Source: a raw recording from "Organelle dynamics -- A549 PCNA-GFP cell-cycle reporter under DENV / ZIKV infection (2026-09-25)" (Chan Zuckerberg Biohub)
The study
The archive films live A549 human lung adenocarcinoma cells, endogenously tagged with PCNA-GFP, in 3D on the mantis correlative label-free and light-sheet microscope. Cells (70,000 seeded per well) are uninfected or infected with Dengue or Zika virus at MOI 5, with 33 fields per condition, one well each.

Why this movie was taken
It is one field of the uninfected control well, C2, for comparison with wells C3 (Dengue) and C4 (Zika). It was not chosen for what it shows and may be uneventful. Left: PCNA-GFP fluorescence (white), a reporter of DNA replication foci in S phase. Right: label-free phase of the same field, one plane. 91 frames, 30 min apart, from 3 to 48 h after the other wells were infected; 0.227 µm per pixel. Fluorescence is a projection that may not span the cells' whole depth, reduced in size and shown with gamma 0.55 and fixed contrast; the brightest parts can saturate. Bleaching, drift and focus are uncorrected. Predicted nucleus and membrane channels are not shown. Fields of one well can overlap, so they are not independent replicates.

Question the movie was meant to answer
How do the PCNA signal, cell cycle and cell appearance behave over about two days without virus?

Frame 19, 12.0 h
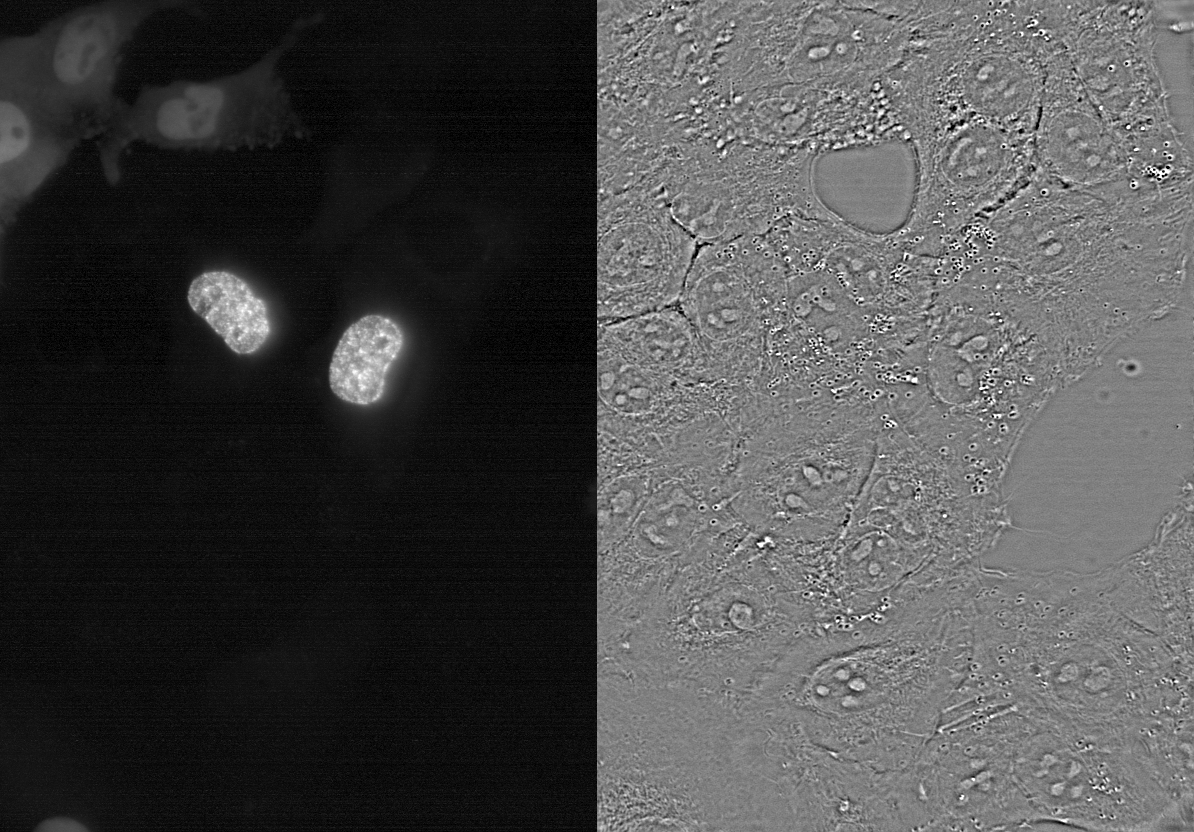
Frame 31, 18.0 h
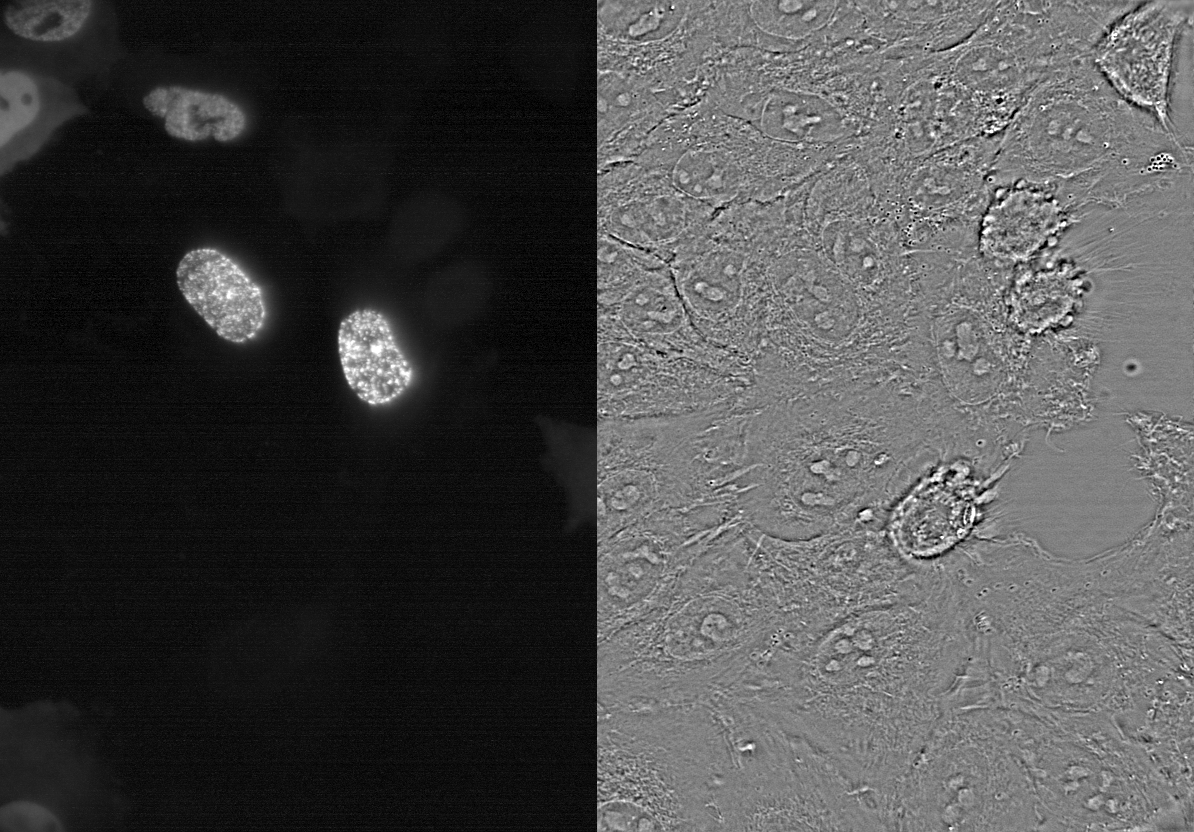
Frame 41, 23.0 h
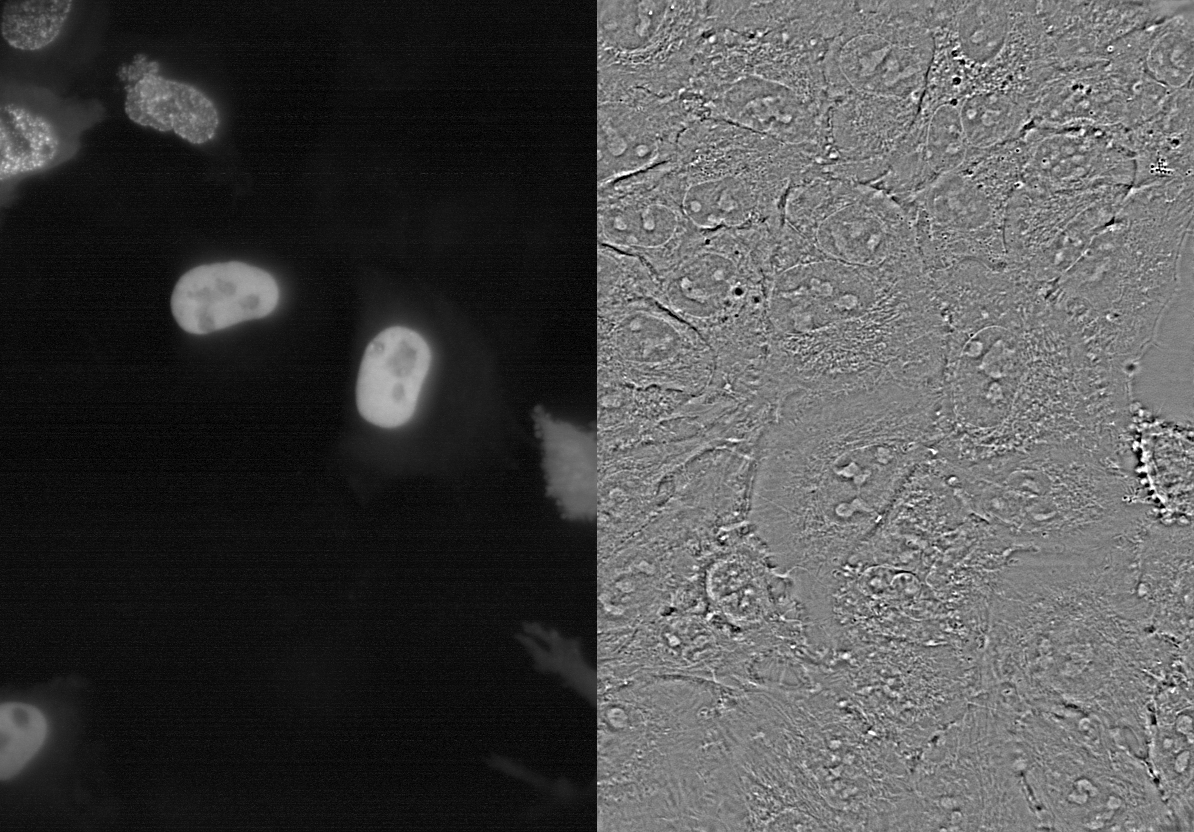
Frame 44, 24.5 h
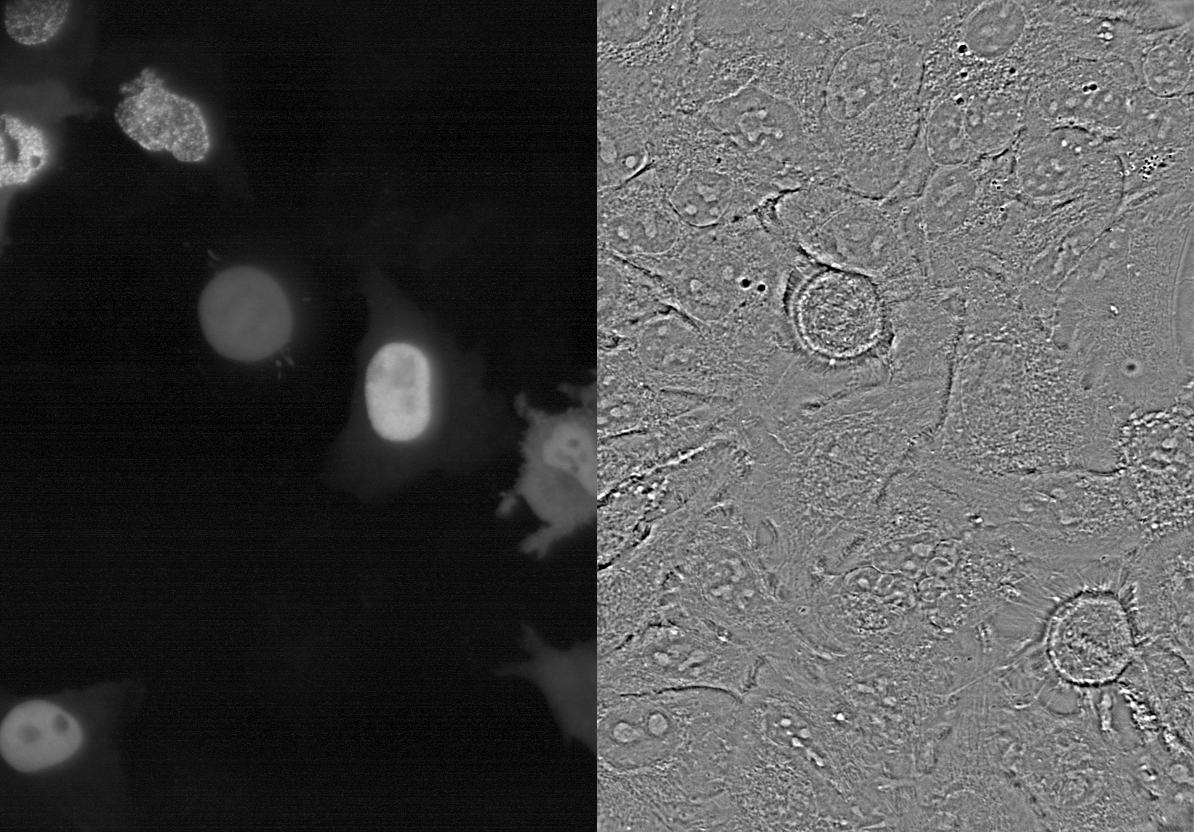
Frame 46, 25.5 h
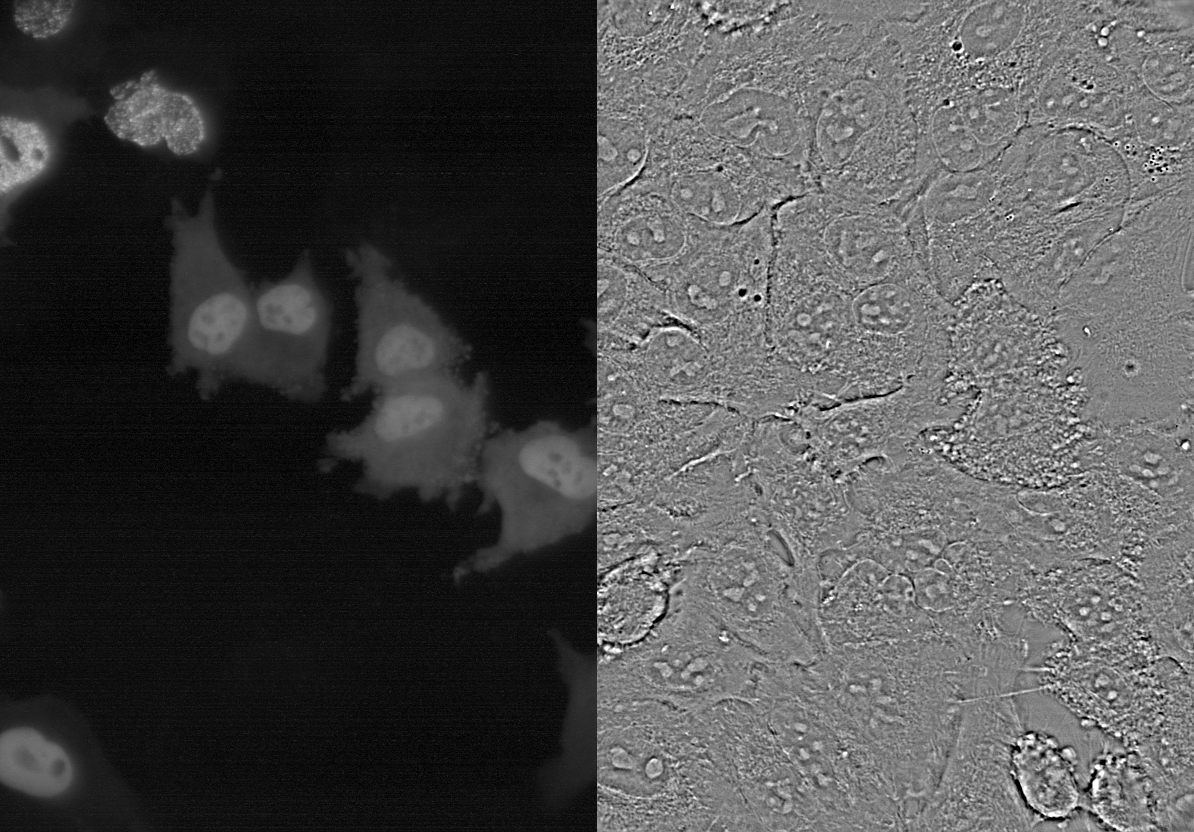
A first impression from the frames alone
Sister cells decide alike early in the movie and split in every readable pair later. Seen: the central sisters (probable siblings) entered S about 1 h apart and divided within 0.5 h of each other, and the upper-left daughters both entered S between 14.0 and 14.5 h. Their progeny then diverge. In each of three pairs one nucleus gains PCNA foci (about 35, 40.5 and 46.5 h) while its sister stays smooth to 48 h. Inference: concordance was lost with generation, density, medium age or accumulated light dose. A damage or p21 inheritance model would predict this drift, whereas a fixed random G1 exit would not. Only five related pairs are readable, so chance remains possible.

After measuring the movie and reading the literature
Sister cells do not reliably drift apart later
In one movie of untreated lung cancer cells two late-born sister pairs (from two mothers thought to be sisters) split in when they began copying DNA while the early pairs matched, but in other fields of the same well one of seven early pairs also split and one of two readable late pairs matched, so a drift with time is not shown.

When a cell divides, its two daughters may start copying their DNA together or one may wait. PCNA-GFP shows the start as a smooth nucleus turning speckled. The first reader saw matched daughters early in this movie and split daughters later, and inferred that concordance is lost with time, light or culture age.

What speaks against it comes first. The tests that would establish a drift (many independent families, local density, lower light, p21 or 53BP1 staining) cannot be run here. Those that can do not support it: across 12 pairs a censored comparison of early and late births gives p=0.10, and without this movie p=0.86, though with only two late pairs left.

The timings themselves mostly hold. The upper-left daughters, born at 10.5 h, both enter S at 14.5 h. The central pair enters 0.5-1 h apart, but nobody saw it born. Two of three late pairs split: one daughter enters at 35.0 h and one at 40.5-41 h while their sisters stay smooth to 48 h, gaps of at least 13 h and 7 h. Their mothers are probably sisters, so these are cousin families. Speckled neighbours share the frames, so lost focus, bleaching or the projection is an unlikely cause. The third pair is not a shown split: its first daughter enters 1.5 h before filming ends.

Other fields of the well hold both outcomes. In 0007 a pair born at 18 h enters 9 h apart. In 0355 a pair born at 27 h enters within 0.5 h, beside a pair born an hour earlier that splits by 7 h. In 0347 a pair born at 14 h pauses jointly for 34 h, and three pairs born near 29-31 h are all unentered at the end, by eye. Gaps over 3 h occur in 1 of 8 pairs born before 20 h and 3 of 4 born at or after 25 h (p=0.067), or 3 of 7 counting the unentered pairs. That cut-off was chosen after the fact; at 1 or 2 h the contrast vanishes (p=1.0, 0.55). In favour of a time effect, the faster daughter's G1 does lengthen with birth time (rho=0.71, p=0.02, n=10).

Cause is untested. Published unperturbed cells show all three outcomes: both daughters cycle in 45 of 64 mitoses, both arrest in 10 and one arrests in 9 (PMC5364389); untreated splits of 1-15 h are reported in 3T3 cells (PMC8703172).

I conclude that the splits are real but of a known kind, and that the apparent drift rests on two related families and short follow-up. A weak true drift (about 0.08) is not excluded. The dataset record reports nothing on this.

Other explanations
1. G1 lengthens with culture time or density and gaps widen with it. For: faster sister's G1 rises with birth time, rho=0.71, p=0.02, n=10 related pairs. Against: gap against faster G1 is only rho=0.54, p=0.11, and the 27 h pair enters together 7-7.5 h after birth. Density not measured. As a contributor about 0.4.
2. Damage or p21 passed unequally, rising with generation or light (first reader). For: known mechanism elsewhere (PMC5364389). Against: no marker or light control; one early split (0007), one late match (0355); in that paper sister p21 levels are alike (R=0.81) and twin arrest (10 of 64) is as common as single arrest (9 of 64), so inheritance alone does not predict loss of concordance. About 0.08; not testable in these movies.
3. Selection and censoring: late pairs are followed for only 15-23 h, and sisters in different phases at frame 1 would not be recognised. Shown to remove 1 of the 3 claimed splits; cannot remove the gaps of at least 13 h and 7 h. As a contributor about 0.9, alone about 0.1.
4. Wrong sisterhood: the divisions of the late pairs are in the film, about 0.03; the early central pair is unproved.
5. Focus loss, projection depth or bleaching hiding foci. The projection may not span the cell, so foci outside it could be missed in a nucleus. Against: the unentered sisters keep sharp nucleoli and smooth texture for hours beside speckled neighbours in the same frames. Below 0.05. The 30 min interval limits each gap to about plus or minus 0.5 h, which does not affect gaps of 7 h or more.

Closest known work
Nearest: PMC5364389 (opened, passages): live p21 and PCNA imaging in unperturbed non-transformed cells. Sister G1 lengths correlate (R=0.53); both daughters cycle in 45 of 64 mitoses, both arrest in 10, one arrests in 9. Same: the three outcomes seen here. Differs: cell type, p21 and 53BP1 measured, no test of birth time in the passages read.
PMC8703172 (opened, part of results): daughters of one mitosis choose differently in full serum, in 20-40% of 3T3 cells entering G0 with gaps of 1-15 h, and in 30% of PC3 daughters with gaps of 1-6 h. Same: untreated splits of similar size. Differs: p27/Cdt1 reporters, other cells, no drift claim in the passages read.
PMC6299096 (opened, passages): colon cancer lineages, sister division times rho=0.73, sister fates alike before and after cisplatin. Differs: division or death times, not S entry.
PMC10359942 (abstract only): glucose loss in the mother sets daughter quiescence through p21.
PMC6039982 (abstract only): A549 pedigrees under a toxin; no S-phase readout.
PMC5464964 (abstract only): endogenous PCNA as a cell-cycle reporter; method.
What is left as new: only a possible drift of concordance with culture time, which is not shown here.

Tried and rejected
- Automatic tracks for three nuclei (R1 and the lower 32.5 h sister in main; one 14 h daughter in 0347) hopped to neighbours; replaced by inspection and fixed-spot texture.
- Fisher cut-off of 3 h was chosen after seeing the gaps; at 1 h and 2 h the contrast disappears.
- The 32.5 h pair as a split: rejected, 1.5 h follow-up.
- Field overlap: no consistent offset of the main movie with others; 0135 and 0355 gave similar offsets in two of four frames, but show different cells and divisions by eye. Edge overlap not excluded.
- Abnormal multi-daughter division in 0355 (frames 36-49): sister pairs undefined, excluded.
- Local density not measured; most cells in the field are PCNA-dim.
- One 29 h pair in 0347 comes from a division that left a micronucleus, so its joint non-entry may not be typical.
- Noted, not pursued: in 0135 one nucleus loses its foci at frames 76-81 and regains them from frame 82.

